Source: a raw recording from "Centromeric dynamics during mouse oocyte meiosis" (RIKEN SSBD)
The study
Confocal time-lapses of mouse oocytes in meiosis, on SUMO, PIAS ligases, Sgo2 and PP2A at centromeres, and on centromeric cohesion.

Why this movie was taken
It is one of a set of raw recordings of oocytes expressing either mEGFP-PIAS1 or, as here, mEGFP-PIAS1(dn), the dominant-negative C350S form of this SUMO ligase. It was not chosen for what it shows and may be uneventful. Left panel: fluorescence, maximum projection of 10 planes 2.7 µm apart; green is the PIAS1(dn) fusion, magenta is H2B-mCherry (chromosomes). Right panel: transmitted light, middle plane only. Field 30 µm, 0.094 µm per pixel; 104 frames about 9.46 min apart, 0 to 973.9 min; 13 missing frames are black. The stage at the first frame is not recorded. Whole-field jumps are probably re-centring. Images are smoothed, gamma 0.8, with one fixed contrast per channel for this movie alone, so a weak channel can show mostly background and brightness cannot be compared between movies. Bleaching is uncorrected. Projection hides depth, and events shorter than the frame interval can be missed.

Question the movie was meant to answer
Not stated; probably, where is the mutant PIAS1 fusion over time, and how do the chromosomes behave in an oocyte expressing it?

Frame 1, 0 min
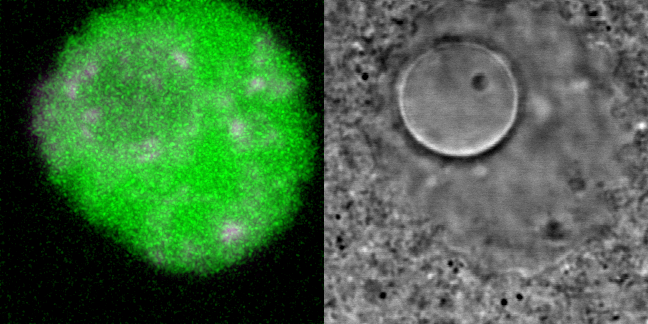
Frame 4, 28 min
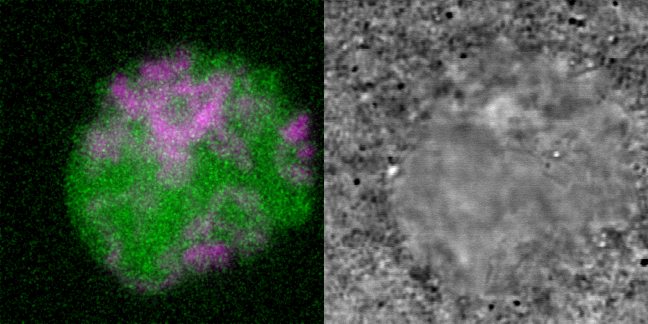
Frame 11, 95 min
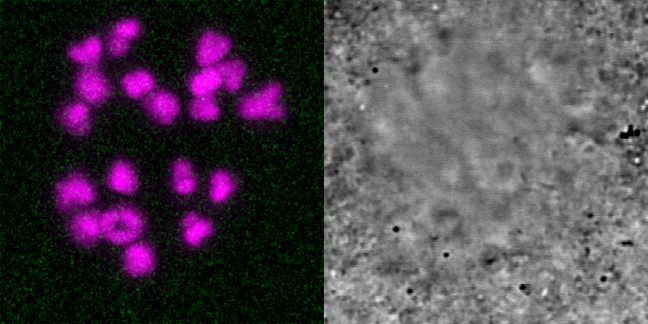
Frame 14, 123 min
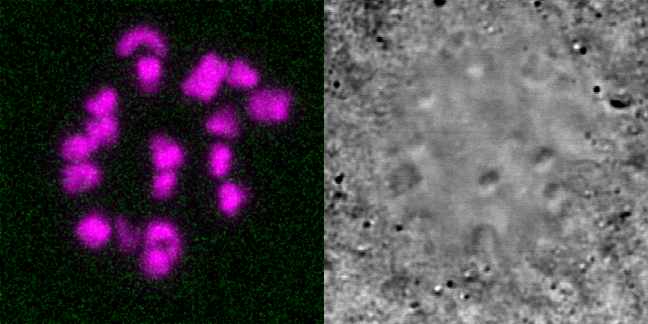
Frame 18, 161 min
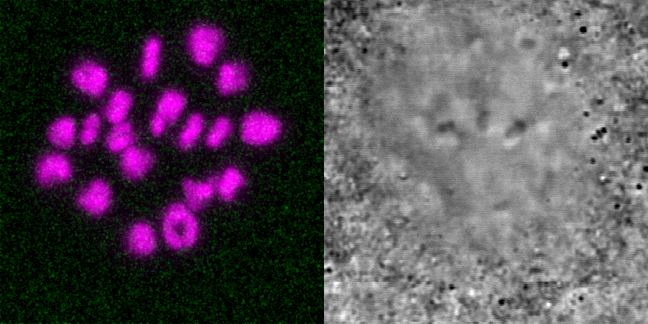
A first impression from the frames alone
Ligase-dead PIAS1 never visibly accumulates on condensed chromosomes, even as its cytoplasmic pool grows. Seen: PIAS1(dn) fills the intact nucleus, is lost at envelope breakdown, and afterwards never stands out on the bivalents, the anaphase sets or the metaphase II plate (0.9-1.1 times nearby cytoplasm in the notes). Earlier comparison, not in these frames: wild-type fusions from the same set do brighten on chromosomes. Dilution alone is a poor explanation, because enrichment stays absent while the cytoplasmic pool rises about fivefold. Inference: stable chromosome binding may need catalytic activity or an intact RING-type domain, for example if PIAS1 is held by SUMO conjugates it makes itself. The dominant negative could then act by capturing soluble partners rather than by occupying centromeres.

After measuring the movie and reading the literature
Ligase-dead PIAS1 does not collect on oocyte chromosomes
In films of live mouse eggs, the normal form of PIAS1, an enzyme that attaches SUMO tags, was brighter on chromosomes than beside them in three of three eggs measured, while a form with one disabling amino-acid change was not in three of three; why is untested.

What cannot be tested comes first: there is no SUMO signal, no single plane, no blot and no matched expression, so these movies show where two proteins are, not why.

PIAS1 attaches SUMO to other proteins. In this oocyte EGFP-PIAS1 with the inactivating C350S change fills the nucleus, spreads when the envelope breaks, and is never clearly brighter on condensed chromosomes than beside them: ratio 0.968 (0.85-1.07) from frame 10, against 1.005 +/- 0.032 for the mask on bare cytoplasm. Two more mutant oocytes agree (0.925, 0.940), making 3 of 3.

The same code finds enrichment in 3 of 3 wild-type oocytes (means 1.54-1.59; lowest frame 1.10, highest mutant frame 1.09). In metaphase I at the same frames it is 1.22-1.36 against 0.90-0.98. Inside the intact nucleus wild-type follows chromatin (r 0.46-0.65), the mutant does not (r -0.11 to 0.09). At anaphase I, 3 of 3 mutants lack the bright foci seen in the one usable dividing wild-type oocyte, L8, but L8 has several times more cytoplasmic signal, so this is suggestive.

Against the reading: wild-type also falls to about 1 just after envelope breakdown in two oocytes; early frames sit on the display floor; L8's foci measure overlaps the mutants in frames 10-30; and only one wild-type oocyte shows a roughly steady rise. The quoted fivefold cytoplasmic rise is reproduced (5.0) but its low end is clipped. The best match of stage and level, on a rough noise scale, is L14 (1.94 units, ratio 1.33) against L19 (1.57 units, 0.93). Low expression is therefore unlikely, not excluded. Maximum projection could hide weak single-plane binding but treats both constructs alike.

For the cause I give about 50% to PIAS1 being held by chromosomal SUMO that the dominant negative prevents, and about 30% to local damage in the mutated domain. The nearest paper opened, PMC4907222, supports the first by showing SUMO-dependent placement of PIAS1, and cuts against it because the ligase-dead form there still localises. C350S also still binds GATA4. That the mutant captures soluble partners is untested.

Ding et al. 2018, the probable source, was not read; both constructs share its Figure S2C label, so the contrast is probably displayed there. What remains new against papers opened is the loss of chromosome enrichment in live oocytes, from the intact nucleus on. Deciding test: wild-type PIAS1 with SUMO E1 inhibited or its SUMO-interacting motif mutated, with SUMO2/3 staining of mutant oocytes.

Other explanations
1. C350S damages the SP-RING domain so a direct contact is lost, whatever the SUMO level (about 30%). FOR: C350 lies in that domain. AGAINST: it enters the nucleus and binds GATA4 like wild-type through a region containing that domain (PMC3334497). Not excluded.
2. Lower expression or detection failure (about 5%). AGAINST: approximate match in both stage and level, L14 frames 36-43 (1.94 units, ratio 1.33) against L19 frames 44-51 (1.57 units, 0.93); wild-type is 1.18-1.50 at about 1-5 units, mutants 0.90-0.99 at 4.7-5.9. FOR: the noise scale is rough (non-zero intercept, floor clipping), the latter mutant values are metaphase II, and anaphase levels are unmatched.
3. Saturation by excess mutant (about 4%). FOR: mutant nuclear signal about 2-5 times wild-type (16-28 against 6-7.5 units). AGAINST: still absent after dilution.
4. Stage difference (about 4%). FOR: mutants divide, L6 and L14 do not. AGAINST: metaphase I differs at the same frames.
5. H2B bleed-through raising wild-type (about 2%). AGAINST: condensed chromosomes with brighter mCherry show less green excess than nuclear chromatin, though floor clipping weakens this; L8 foci differ from the H2B pattern.
6. Cleaved or truncated fusion (about 5%). AGAINST: strong nuclear retention. No blot.

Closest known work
NEAREST OPENED: PMC4907222: PIAS1 localisation depends on its SUMO-interacting motif and SUMOylated PML. Same: PIAS1 and a dead mutant of the same RING cysteine region. Differs: ligase-dead C351A still localises; human interphase cells. LEFT AS NEW against it: loss of chromosome enrichment by the dead form in live mouse oocytes, including the intact nucleus, unless Ding 2018 reports it.
PMC3474960 (opened review): PIASy reaches kinetochores through its N-terminus and Rod/Zw10; GFP-PIAS3 at unattached kinetochores. Differs: other family members, non-catalytic route.
PMC5222697 (opened): worm PIAS GEI-17 at the oocyte midbivalent, auto-SUMOylated. Differs: species, site; no dead-form localisation in passages read.
PMC9194678 (opened): SUMO and PML around mouse oocyte chromosomes; no PIAS in passages read.
PMC3334497 (opened): C350S binds GATA4 like wild-type; not a localisation test of PIAS1.
PMC4049815 (opened): C-terminal truncation is cytoplasmic; no C350S in passages read.
PMC12436617 (opened): cites Ding 2018.
Ding 2018: not opened, probably closest.

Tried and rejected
Raw cross-movie brightness (scaled per movie) rejected; within-frame ratios and an approximate noise scale used. Frames before about 60 rejected as a strong test in the mutants (28-41% zero pixels at frames 10-40 in L19). Mask/ring ratio before breakdown rejected as geometrically invalid. The drop at breakdown needs no special loss: 13-27 fold in mutants, near what mixing a ~25 µm nucleus into a ~75 µm oocyte gives (inference from typical size). L8 after about frame 80 shows the polar body; its ratios there are kept in the mean but not used for staging. L6 and L14 null masks too few (n=6, 7). No report of C350S/C351 on chromosomes found. PROJECTION: maximum projection can hide enrichment confined to one plane and lowers all ratios; it was applied alike to both constructs, so it is unlikely to create the gap. Means could hide foci; the 99th percentile was checked too.

